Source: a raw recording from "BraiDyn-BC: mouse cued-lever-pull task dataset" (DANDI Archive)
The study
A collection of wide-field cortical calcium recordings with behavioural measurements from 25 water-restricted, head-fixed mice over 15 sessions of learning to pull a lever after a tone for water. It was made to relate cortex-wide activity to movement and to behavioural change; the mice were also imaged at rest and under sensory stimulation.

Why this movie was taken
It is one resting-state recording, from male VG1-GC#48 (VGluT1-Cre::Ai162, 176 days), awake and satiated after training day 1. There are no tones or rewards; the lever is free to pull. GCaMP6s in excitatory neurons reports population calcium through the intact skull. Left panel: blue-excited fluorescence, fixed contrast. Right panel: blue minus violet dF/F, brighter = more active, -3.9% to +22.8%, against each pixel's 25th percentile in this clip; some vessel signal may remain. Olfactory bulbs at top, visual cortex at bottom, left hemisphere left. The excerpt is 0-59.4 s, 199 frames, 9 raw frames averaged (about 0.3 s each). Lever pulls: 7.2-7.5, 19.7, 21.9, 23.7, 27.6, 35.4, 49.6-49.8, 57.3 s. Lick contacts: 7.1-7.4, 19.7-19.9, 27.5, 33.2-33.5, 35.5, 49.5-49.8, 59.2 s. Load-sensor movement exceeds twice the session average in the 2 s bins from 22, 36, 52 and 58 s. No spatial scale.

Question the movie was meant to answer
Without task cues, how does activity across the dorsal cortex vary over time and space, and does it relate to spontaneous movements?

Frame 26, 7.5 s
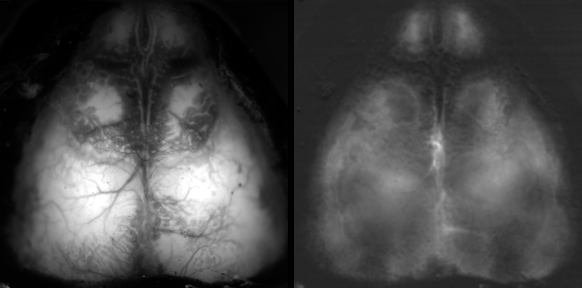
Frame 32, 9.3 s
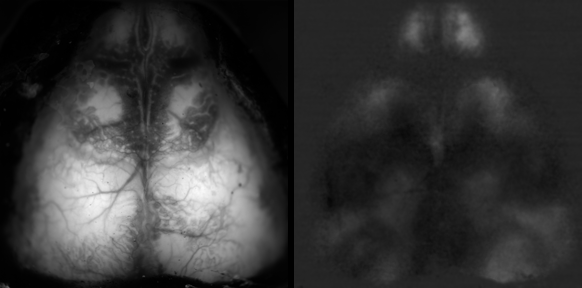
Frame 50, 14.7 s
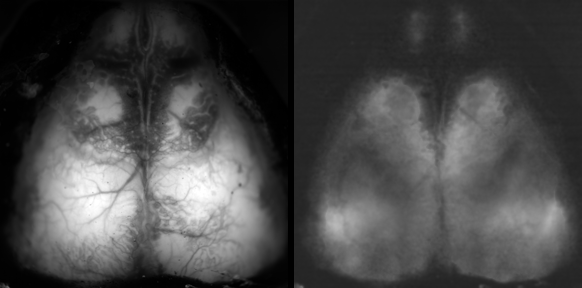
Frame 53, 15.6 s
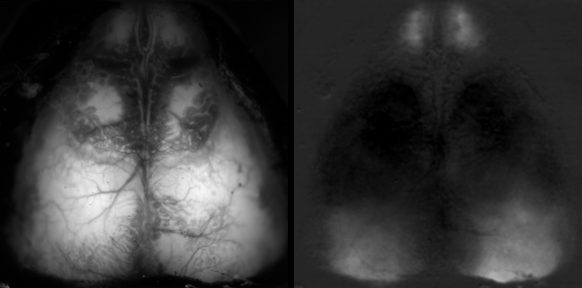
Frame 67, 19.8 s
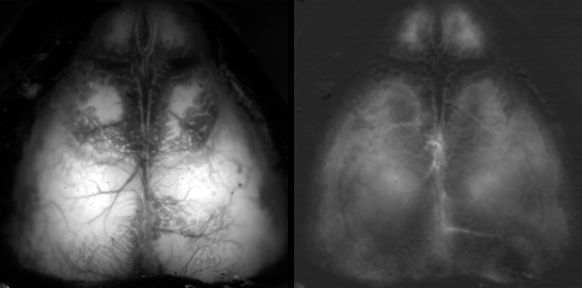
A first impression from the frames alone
The abrupt midline vein flash seems to follow lick contacts rather than lever pulls. Seen: the sinus and a side vein flip bright at 7.5, 19.8, 27.6, 33.3-33.6 and 35.4 s. Each lies within about 0.3 s of a logged lick, and the 33.3 s flash has no pull. A midline signal is also present after the 49.5 s licks and grows before and around the 59.2 s lick. The pulls without a lick (21.9, 23.7, 57.3 s) show no flash, and the sinus is dark at 57.6-57.9 s. My notes called this movement-linked without separating lick from pull. Inference: jaw, tongue or swallowing effort, or a brief breath change, may alter venous pressure or drainage, or shift the brain vertically. If so, it marks orofacial action inside the imaging data and is a lick-locked contaminant of hemodynamic correction. Caveats: few events, and the sustained signal at 52.5-54.3 s accompanies body movement without a lick.

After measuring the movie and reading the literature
Brain's midline vein brightens abruptly during brief actions
In four head-fixed mice, 35 of 36 sudden brightenings of the large vein along the brain's midline came within about a third of a second of a logged lick or lever pull, 8 of them at pulls without a lick, so the flash goes with brief actions in general and probably reflects a short drop in the blood the vein holds.

What could not be tested comes first. These clips carry no respiration, pressure, EMG or depth measure, so the cause of the flash is unknown. The test of lick specificity could be run, and it came out against it in three of five other movies.

The observation is real. In the main movie the sagittal sinus and a posterior side vein brighten abruptly at six of seven licks and at none of three pulls without a lick. By a stricter isolated-peak rule it is five of seven, because after 35.4 s the sinus stays bright.

Across six movies and four mice there are 36 isolated flashes. Thirty-five lie within 0.3 s of a logged lick or pull: 27 near a lick, 8 near a pull only. In the same mouse two days later, pulls without licks at 9.9, 13.8, 17.9 and 56.6 s flash like licked ones. Another mouse, rec_16131014, follows the reader's pattern, with none of 16 unlicked pulls flashing, but has only two flashes. Licking raises flash size within movies in the anterior sinus (p=0.002) but not in the posterior sinus (p=0.20). Action is not sufficient either: 26 of 46 lick bouts and 31 of 75 pulls carry a flash. Actions are frequent, and against shifted times the link is below 0.05 in four movies of six.

The signal looks vascular. Its maps trace the sinus and bridging veins in five movies, and 35 of 36 events also rise in reconstructed violet light. The exception, with no action nearby, does not. The sixth movie, rec_16130677, has one event with a broad midline band, medial cortical activity, and a shift fit that could explain about half of it. Elsewhere fitted in-plane shift is tiny and predicts little or the wrong sign where compared. A short fall in venous blood is the simplest reading. Vertical brain movement squeezing the sinus would look alike, and licking is reported to move the brain.

The dataset paper's passages do not mention it. The nearest paper opened, PMC11931294, reports an early haemoglobin fall in large midline veins at locomotion onset; dural constriction with locomotion is also known. What is left as new is the short timing with licks and pulls, the spread over the dorsal venous tree, and its survival in a subtraction-corrected image. Nine-frame averaging hides the order within 0.3 s, but the flash is in the blue panel before subtraction. Full-rate channels with jaw video, respiration and abdominal EMG would decide the cause.

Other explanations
1. Lick or orofacial effort specifically, about 10%. For: 6/7 licks against 0/3 unlicked pulls in the main movie; 0/16 unlicked pulls in rec_16131014; within-movie lick effect +1.8 MAD, p=0.002 in the anterior sinus. Against: posterior sinus p=0.20; 8 of 36 flashes have no lick within 0.3 s but a pull; 20 of 46 lick bouts have no flash, including an 8 s bout in rec_16130885. Jaw or tongue movement without spout contact is not logged, so this is not excluded.
2. Vertical brain movement or compression of the sinus, about 30%. Same timing and both channels expected. A paper states licking and chewing strongly drive brain movement. Not separable here.
3. In-plane shift, under 5%. Fitted shifts are at most 0.06 px, R2 0.03-0.23 in six movies; the predicted sinus change has the wrong sign in 4 of 5 movies where it was compared. In rec_16130677 it has the same sign and about half the size, so that event is not protected from this rival.
4. Calcium under the sinus, under 5%: violet rise, vein-shaped maps, one-frame decay. In rec_16130677 medial cortex also brightens strongly, so there a calcium share is likely.
5. Gross body movement, under 10%. In the main movie the bins from 22, 52 and 58 s have no isolated flash; the bin from 36 s follows the 35.4 s flash, with the sinus still raised up to 5.3% and no isolated flash above 2%.

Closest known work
PMC11931294 (Eyre 2025; passages opened), the nearest. Same: head-fixed awake mice, early fast fall of total haemoglobin in large midline veins draining to the sagittal sinus at voluntary movement onset, not scaled by movement size. Differs: treadmill locomotion, optical spectroscopy, one region. Left as new: 0.3-0.6 s events at licks and lever pulls, across the whole dorsal venous tree, remaining after blue-minus-violet subtraction.
PMC4181491 (abstract opened): most dural vessels constrict during locomotion; differs in method and vessels. The full paper PMC4764666 was not available.
PMC12119086 (passages opened): GFP control shows behaviour-linked rises from vessel changes, suspects the sagittal sinus as an occlusion source, names licking and chewing as drivers of brain movement; no lick-aligned sinus signal in the passages read.
PMC8802326 (passages opened): brief body motions change blood volume; intracranial pressure rises before locomotion.

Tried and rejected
Lick specificity: came out against in 3 of 5 other movies. Pulls of 0.3 s or longer as driver: p=0.38 and 0.42, although in rec_16130877 all 4 long unlicked pulls score high. Load-sensor movement: no consistent match. In-plane shift: too small.
Correction to my first draft: the '3 of 3' licked pulls in rec_16131014 are 2 flashes, since two pulls share one.
Could processing make it? Averaging 9 raw frames sets the 0.3 s limit and may blur or shrink flashes, and hides order within a frame. It is not explained by the subtraction alone, since it is in the blue panel before subtraction. Excerpting to 59.4 s limits counts. Violet was rebuilt from 8-bit panels, and damping of dim pixels could inflate violet at the sinus (0.16-0.20 of maximum brightness); the side vein, at about 0.4, also rises in violet in all three movies of this mouse. Frames averaged for maps were selected as flashes; sinus regions in other mice were placed by eye using jump maps; the 2% threshold is arbitrary.

